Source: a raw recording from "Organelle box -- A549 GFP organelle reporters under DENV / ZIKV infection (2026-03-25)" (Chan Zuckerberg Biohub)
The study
Live human A549 lung adenocarcinoma cells, each well carrying one GFP-tagged organelle marker, were imaged in 3D every 6 hours on a spinning-disk confocal in four conditions: two uninfected wells, one with Dengue virus and one with Zika virus. The collection lets organelles and cell morphology be compared with and without infection.

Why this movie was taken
It is one field of uninfected control well B2, one of 16 uninfected fields (wells A2 and B2) with this marker; 9 Dengue and 9 Zika fields share its layout and contrast. Left: GFP-tagged H2BC21, a chromatin marker, as a maximum projection that may not span the whole cell depth (gamma 0.7; the brightest parts can saturate). Right: label-free phase reconstructed from brightfield, one plane. Scale 0.353 µm per pixel. There are only 4 frames, at 0, 6, 12 and 18 h after the first; no virus was added to this well. Cells can move, divide or detach unseen between frames. Bleaching, drift and focus are not corrected. Fields of one well may overlap and are not independent replicates. The field was not chosen for what it shows and may be uneventful.

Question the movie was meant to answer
Without virus, what do the nuclei (number, shape, brightness, chromatin texture) and the cell layer look like over 18 h, and what, if anything, changes?

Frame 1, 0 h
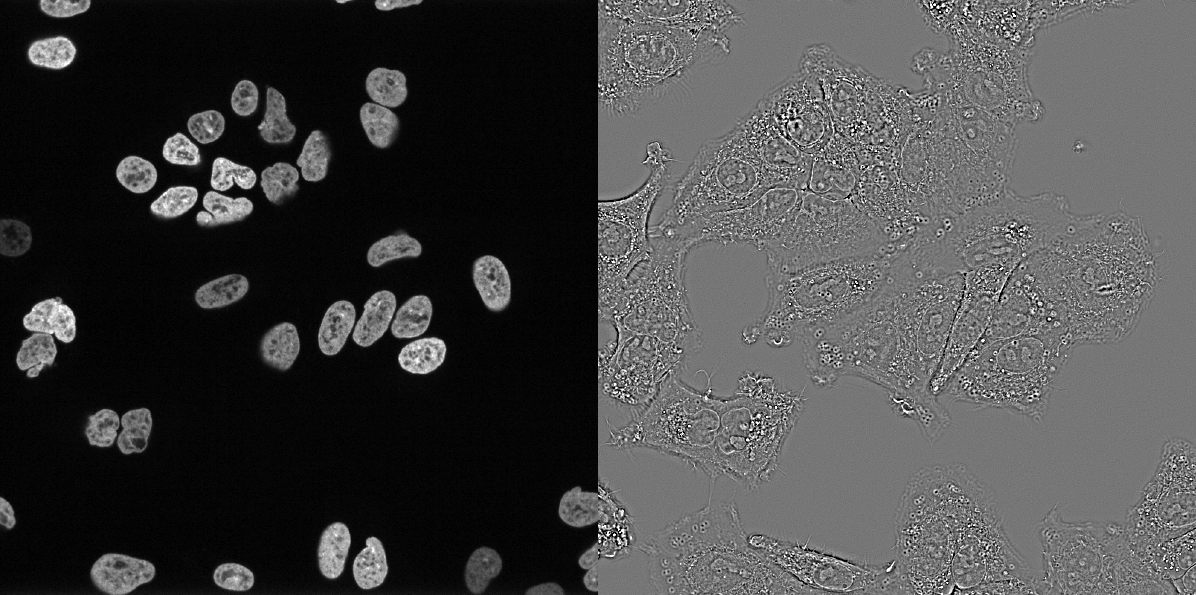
These A549 cells are an epithelial-like lung carcinoma line that spreads flat, adheres in islands and divides roughly once a day in good culture. GFP-tagged H2BC21 is a core histone, so its signal follows DNA packed in nucleosomes: dense chromatin is bright, and nucleoli, where ribosomes are made, appear as dark holes. Dengue and Zika replicate mainly on ER membranes in the cytoplasm, so any nuclear change would probably be indirect. This uninfected well shows how much nuclei vary and change without virus.

At the start the population looks alive and in interphase. Just under forty nuclei, some cut by the field edge, have mottled chromatin and nucleolar holes, and none shows condensed mitotic chromosomes. The cells are well spread, with granular cytoplasm and fine fibres at some free edges, and bare substrate, about a third of the field, leaves room to migrate and grow.

The nuclei are far from uniform. Many are smooth ovals, but several are folded or deeply lobed, and a few carry small buds or micronucleus-like bodies. Such shapes are common in aneuploid cancer lines and probably reflect past segregation errors or a weak nuclear envelope, so here they cannot be blamed on infection. Brightness differs severalfold, probably through unequal tag expression, though DNA content and nuclear height may contribute.

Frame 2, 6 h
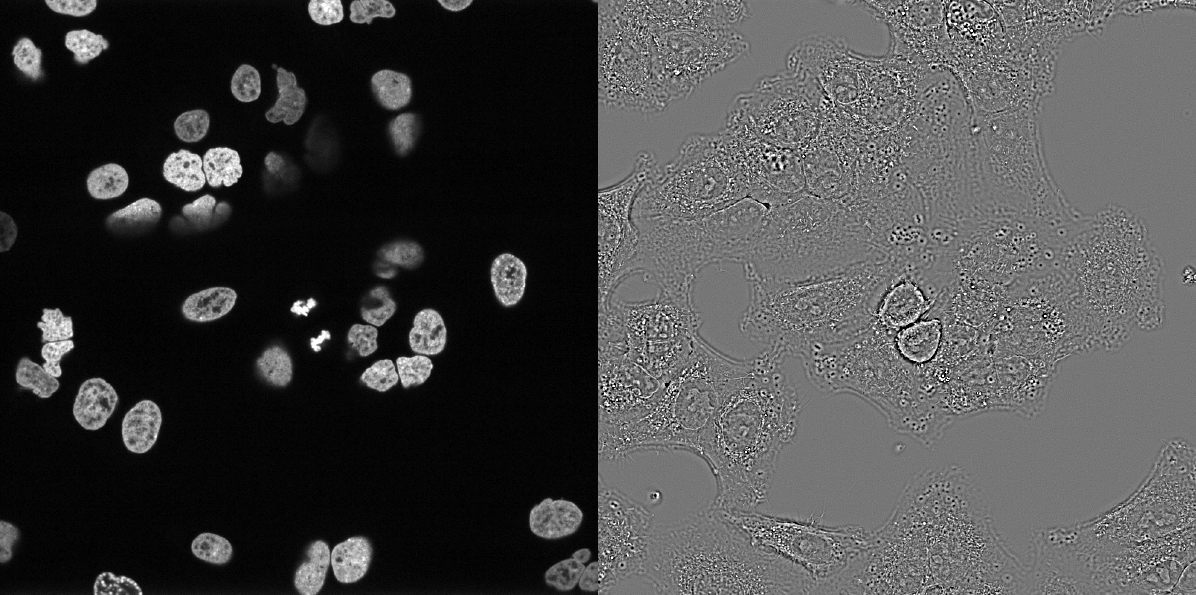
The cell cycle is running in this uninfected layer: a cell in the central island has just separated its chromosomes. H2BC21 marks two small, compact, very bright chromatin masses about 13 µm apart, each inside a rounded daughter cell pressed against its sister in phase. Still-condensed chromosomes and nearly separated cell bodies suggest telophase with cytokinesis well advanced. Beside it, four oval nuclei have become five, mostly smaller, plus the dividing pair, so other divisions probably finished unseen. A nucleus at the lower edge has a bright rim and beaded, clumped chromatin in a still-flat cell, probably prophase, but it is cut off. In all, visible nuclei reach the mid-40s.

The paired nuclei in the lower-left island have grown from about 150–180 to 235–245 µm² in projection, among the largest here, and moved apart. Sisters growing in G1 would do this, but so would nuclei later in interphase that flatten as their cells spread. In the left island two bright nuclei lie flat against each other, the lower one waisted, where a single folded outline lay before: new sisters, or two nuclei that had overlapped.

Cells have also spread, narrowing the inlet between islands. Several nuclei in the upper island fade across part of their width, more likely because they lie partly outside the projected depth than because chromatin was lost.

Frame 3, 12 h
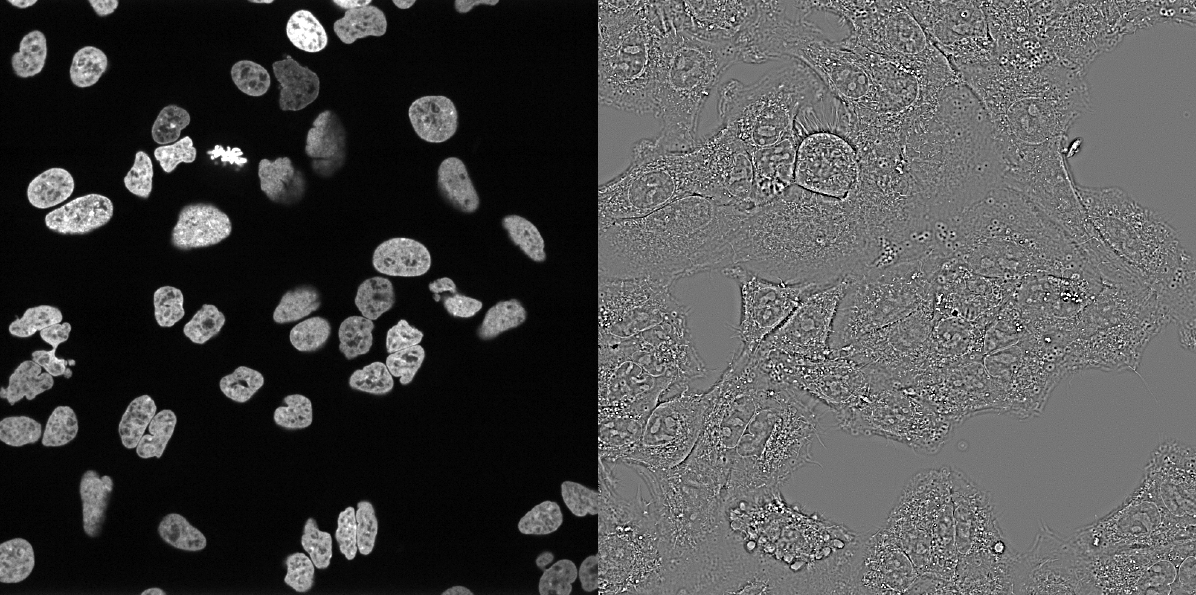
The layer is proliferating without virus, and visible nuclei rise from the mid-40s to just under 60, about three times the gain of the first six hours. Two interphase nuclei sit where the telophase pair was, consistent with completed division and chromatin decondensation. Beside them the group of five is still five: a close pair with a sharp border could be new sisters or the small pair of 6 h rearranged. Clearer are the lower-left island, where two ovals of about 240 µm² give way to two pairs of 150–175 µm² nuclei, and the lower edge, where one large nucleus gives way to two narrow ones side by side; both fit divisions finished unseen.

In the upper island another cell is in mitosis: it has rounded up, still tethered by retraction fibres, and H2BC21 marks an irregular chromosome plate about 13 µm long with a few bits beside it, perhaps chromosomes not yet aligned.

In the left island two bright lobes are joined by a thin bridge, with two micronucleus-like bodies. This could be a chromatin bridge from faulty segregation, or a deepening constriction of the nucleus already waisted there at 6 h.

A lower cell has retracted and blebbed, yet its chromatin is neither condensed nor fragmented and its nucleus is slightly larger and dimmer: stress or early injury, without infection. Most upper nuclei that faded have regained signal, supporting a depth effect. Cells have filled the central inlet.

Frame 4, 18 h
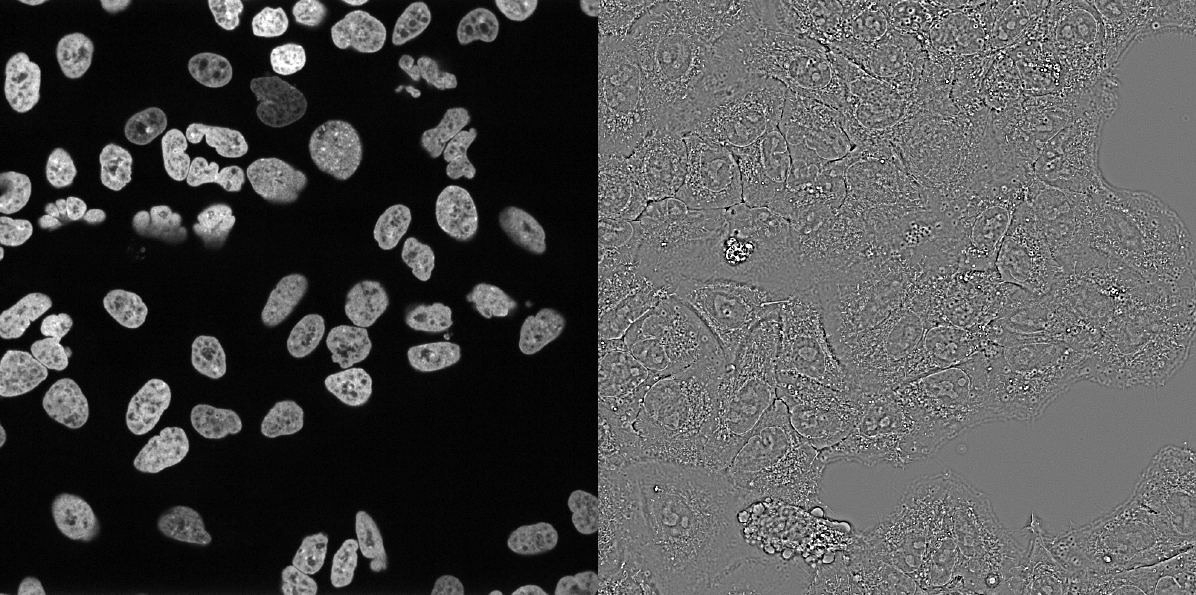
The layer kept growing without virus: visible nuclei rose from just under 60 to about 70, and cells covered the left-hand gap and advanced into others, leaving about a tenth of the field bare. No mitosis is caught, but snapshots 6 h apart easily miss one; in the upper island a very large nucleus has given way to two lobed ones, probably sisters. Where the chromosome plate was, two lobed interphase nuclei face each other, probably its daughters; chromosomes lagging outside the main mass could produce such lobes. No border shows between them in phase, so incomplete cytokinesis is possible, though one plane can miss it. A third lobed nucleus beside them lies across a cell border. The close pair at 12 h has separated and most lower-left nuclei have enlarged to about 235 µm², as expected in G1.

Misshapen nuclei persist. The bridged lobes at left remain narrowly joined with a small bud. One nucleus in the upper island is split into several lobes and another near the right-hand gap lies in several pieces, perhaps after unseen faulty divisions.

The blebbed lower cell is still contracted and vesicle-packed, yet its nucleus is intact, over a third larger than at 6 h and about 40% dimmer. Swelling or flattening, or partial loss of focus, fits this better than apoptotic shrinkage. Faint H2BC21 specks near a dense vesicular body probably mark cell remains. Growth, misshapen nuclei and occasional sick cells are therefore baseline here, not infection signs.

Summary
These A549 cells form an adherent layer that grows as cells spread, move and divide; H2BC21 follows their chromatin as it condenses for mitosis and reopens in G1. At 0 h just under forty interphase nuclei lie in separate islands. By 6 h (mid-40s) one cell is in telophase, with two compact chromatin masses in rounded sisters. By 12 h (just under 60) two interphase nuclei occupy that site, several large nuclei have given way to smaller pairs, and another cell, rounded on retraction fibres, carries a chromosome plate with bits beside it. By 18 h (about 70) lobed interphase nuclei stand there, and cells have closed most central and left-hand gaps. Division explains part of the rise, but cells crossing the field edge may add to it. Alongside growth, some nuclei remain lobed or bridged. One narrow lower cell is contracted and blebbed at 12 and 18 h with its nucleus intact, larger and dimmer, and at 18 h a vesicular body beside H2BC21 specks probably marks a dead cell.

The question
Partly answered. Without virus, nuclei increase roughly 1.8-fold over all four frames, bare substrate falls from about a third to a tenth of the field, and the islands merge into a fuller layer. Most interphase nuclei stay oval with mottled chromatin and dark nucleoli; a lobed, budded or bridged minority is present from 0 h. Strong condensation appears only in the dividing cells at 6 and 12 h and a probable prophase nucleus cut by the edge at 6 h. Brightness varies severalfold between nuclei, with no evident shared trend, but incomplete depth coverage (from 6 h on), saturation of mitotic chromatin and uncorrected bleaching limit that comparison. Six-hour gaps hide most divisions and leave lineages uncertain. One field gives a qualitative baseline; division and death rates need the other uninfected fields, and a viral effect needs the infected ones.

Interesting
1. The two lobed nuclei at 18 h, where the plate with stray chromatin lay at 12 h, could be daughters whose lagging chromosomes reformed separate lobes, perhaps sharing one cell because no border shows between them. Moderate to low confidence, because neighbouring nuclei also moved. Imaging every 3–5 minutes with kinetochore and membrane markers would test it.

2. The left-hand lobed nuclei stay joined by thin chromatin from 12 to 18 h, with micronucleus-like bodies at 12 h; a nucleus there was already waisted at 6 h. This could be a lasting chromatin bridge that risks DNA damage, or one constricted nucleus. Work elsewhere links cGAS activation, an innate immune input independent of virus, to bridges after mis-segregation but finds it rare (PMC13561860), and micronuclei poor STING activators in HCT116 cells (PMC10837050). Moderate confidence in the link, low in its origin and consequence. Lamin, γH2AX and cGAS staining, with full-depth imaging, would test it.

3. The blebbed cell keeps an intact nucleus for at least 6 h, and it grows by over a third and dims from 6 to 18 h. This may mean slow non-apoptotic injury with swelling, vacuolation or a reversible contraction. Confident in the mismatch, unsure of its cause. Caspase-3/7, annexin V and propidium iodide reporters, with longer imaging, would separate these.

